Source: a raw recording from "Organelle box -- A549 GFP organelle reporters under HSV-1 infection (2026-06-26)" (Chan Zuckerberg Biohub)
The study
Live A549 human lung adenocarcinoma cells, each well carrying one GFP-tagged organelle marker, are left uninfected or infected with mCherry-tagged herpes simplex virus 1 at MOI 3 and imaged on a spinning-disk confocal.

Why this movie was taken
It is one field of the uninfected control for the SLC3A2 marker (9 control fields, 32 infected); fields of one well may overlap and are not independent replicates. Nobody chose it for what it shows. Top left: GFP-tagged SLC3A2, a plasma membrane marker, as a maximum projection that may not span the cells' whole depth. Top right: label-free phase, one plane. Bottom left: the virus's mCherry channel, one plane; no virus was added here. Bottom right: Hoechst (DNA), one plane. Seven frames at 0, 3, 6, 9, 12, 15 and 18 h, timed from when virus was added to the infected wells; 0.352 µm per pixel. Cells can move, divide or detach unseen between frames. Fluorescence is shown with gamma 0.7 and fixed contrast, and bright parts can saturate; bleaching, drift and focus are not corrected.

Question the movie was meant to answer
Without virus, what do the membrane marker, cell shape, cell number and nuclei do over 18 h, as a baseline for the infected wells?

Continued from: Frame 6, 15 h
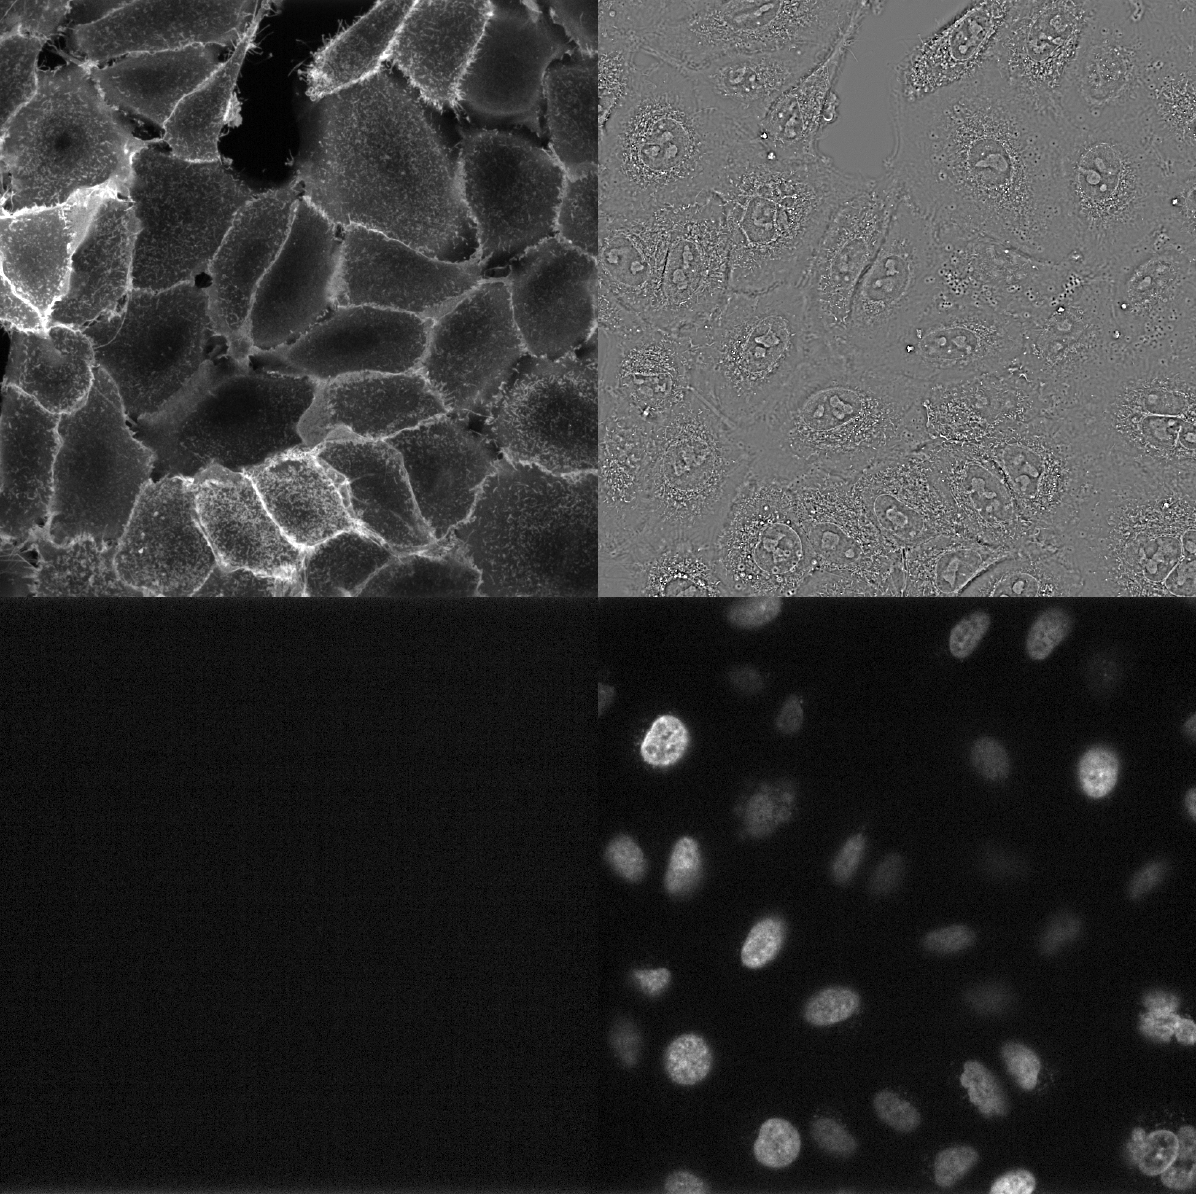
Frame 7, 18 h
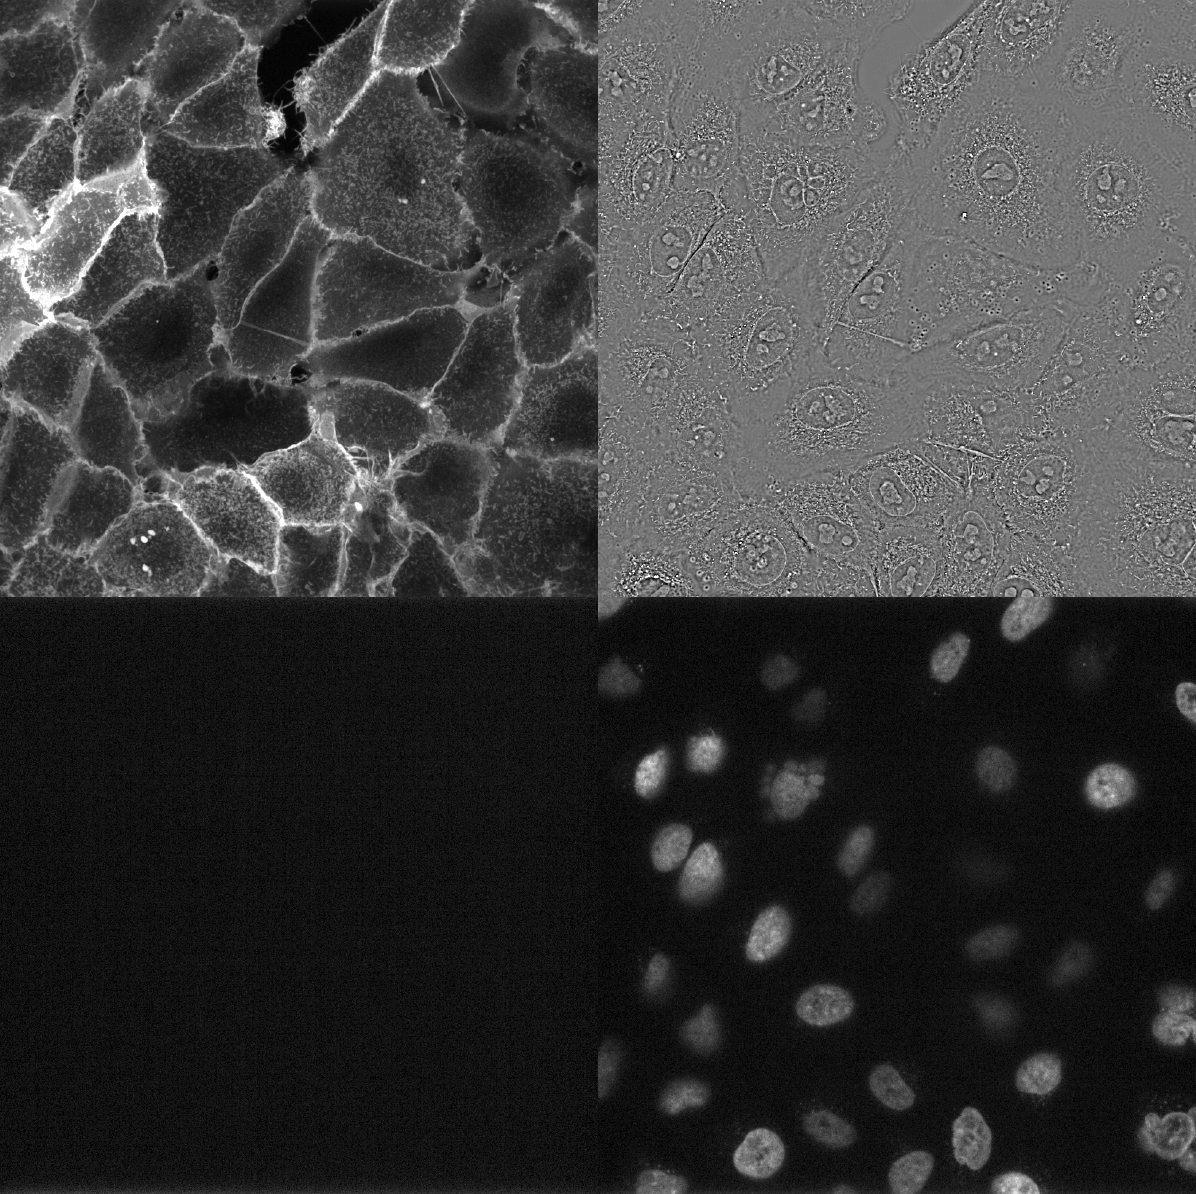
The uninfected culture is still dividing as it approaches confluence. Two broad cells on the left, each with a large bright nucleus at 15 h, have been replaced by pairs of smaller cells. The lower pair's nuclei are small and irregular, as expected soon after mitosis, though both divisions fell between frames.

The layer also stays mobile. Below and right of the bright pair, two neighbours that shared a long contact have pulled apart, leaving SLC3A2-positive strands that are probably retraction fibres, so crowding has not fixed contacts in place. Meanwhile the two cells beside the upper gap broaden and ruffle into it, narrowing it.

A few bright SLC3A2 spots are more prominent in one lower cell; they could be endosomes or surface clumps. The multilobed nucleus persists in an attached cell, so that abnormality is tolerated here.

Over 18 h, nuclei rise from about twenty-five to the high thirties, through division and some immigration. SLC3A2 stays at the surface and contacts, with no widespread rounding or loss, and mCherry stays empty.

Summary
Untreated A549 cells couple growth, movement and division, converting a patchy culture into a nearly continuous layer over 18 h. At 0 h, about twenty-five nuclei lie among separated cells, whose SLC3A2 marks surface projections, free edges and changeable membrane folds. By 3 h cells have crawled and reshaped, and one at the upper edge has probably divided. By 6 h, smaller cells with small, often lobed nuclei have replaced two more probable parents, and similar replacements follow through 18 h. The 12 h metaphase cell is the only mitosis past prophase seen directly: it had rounded up with SLC3A2-positive fibres around it and was gone by 15 h, with two flattened cells probably its daughters. Some lobed nuclei later become smoother, fitting nuclear reshaping after mitosis. As cells spread and meet, SLC3A2 increasingly outlines shared borders, probably where two membranes are apposed. Area without SLC3A2 signal falls from about 36% to 1–2%, though phase shows that lamellae already cover much of it at 0 h. A contact still pulls apart at 18 h, so the crowded layer remains mobile.

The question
The movie answers partly. Without virus, SLC3A2 stays at the surface and its pattern shifts from free-edge projections toward contact lines (0, 6 and 15–18 h). Cells become more polygonal, with no widespread rounding or loss. Nuclei rise from about twenty-five to the high thirties, mostly staying smooth ovals, with transient lobing after probable divisions and a few persistently abnormal shapes. mCherry stays empty. Infected wells should therefore be compared at matched times and densities. Total SLC3A2 remains uncertain because shape, projection depth, saturation and bleaching affect brightness. Three-hour gaps hide most mitoses, immigration raises counts, and one field cannot show well-to-well variation.

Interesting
1. A cell left of centre keeps a fragmented, multilobed nucleus from at least 3 h, when phase resolves its lobes, to 18 h while flat and attached. Failed mitosis or nuclear envelope defects could explain it. I am confident of the shape and fairly confident of its identity, since it moves little between frames. Z-stacks with lamin staining and frequent imaging would test this.

2. The lower bright SLC3A2 pair remains two cells throughout. It broadens by 6 h and its mean signal falls by about half over 18 h; a left-edge cell exceeds it from 9 h, yet it stays brighter than most neighbours. Much of the dimming follows the broadening, so spreading alone does not explain it; expression, membrane packing, depth and bleaching could all contribute. My confidence is moderate. Full-depth integrated GFP, a second membrane marker and lineage tracking would separate them and test whether the level is inherited.

3. Coarse granules right of centre at 6 h appear in both presumed daughters at 9 h, suggesting shared inheritance. They could be lipid droplets, lamellar bodies or vacuoles. My confidence in parentage is moderate, in identity low. Lipid-droplet dye, ABCA3 or LAMP1 labelling with faster imaging would tell.

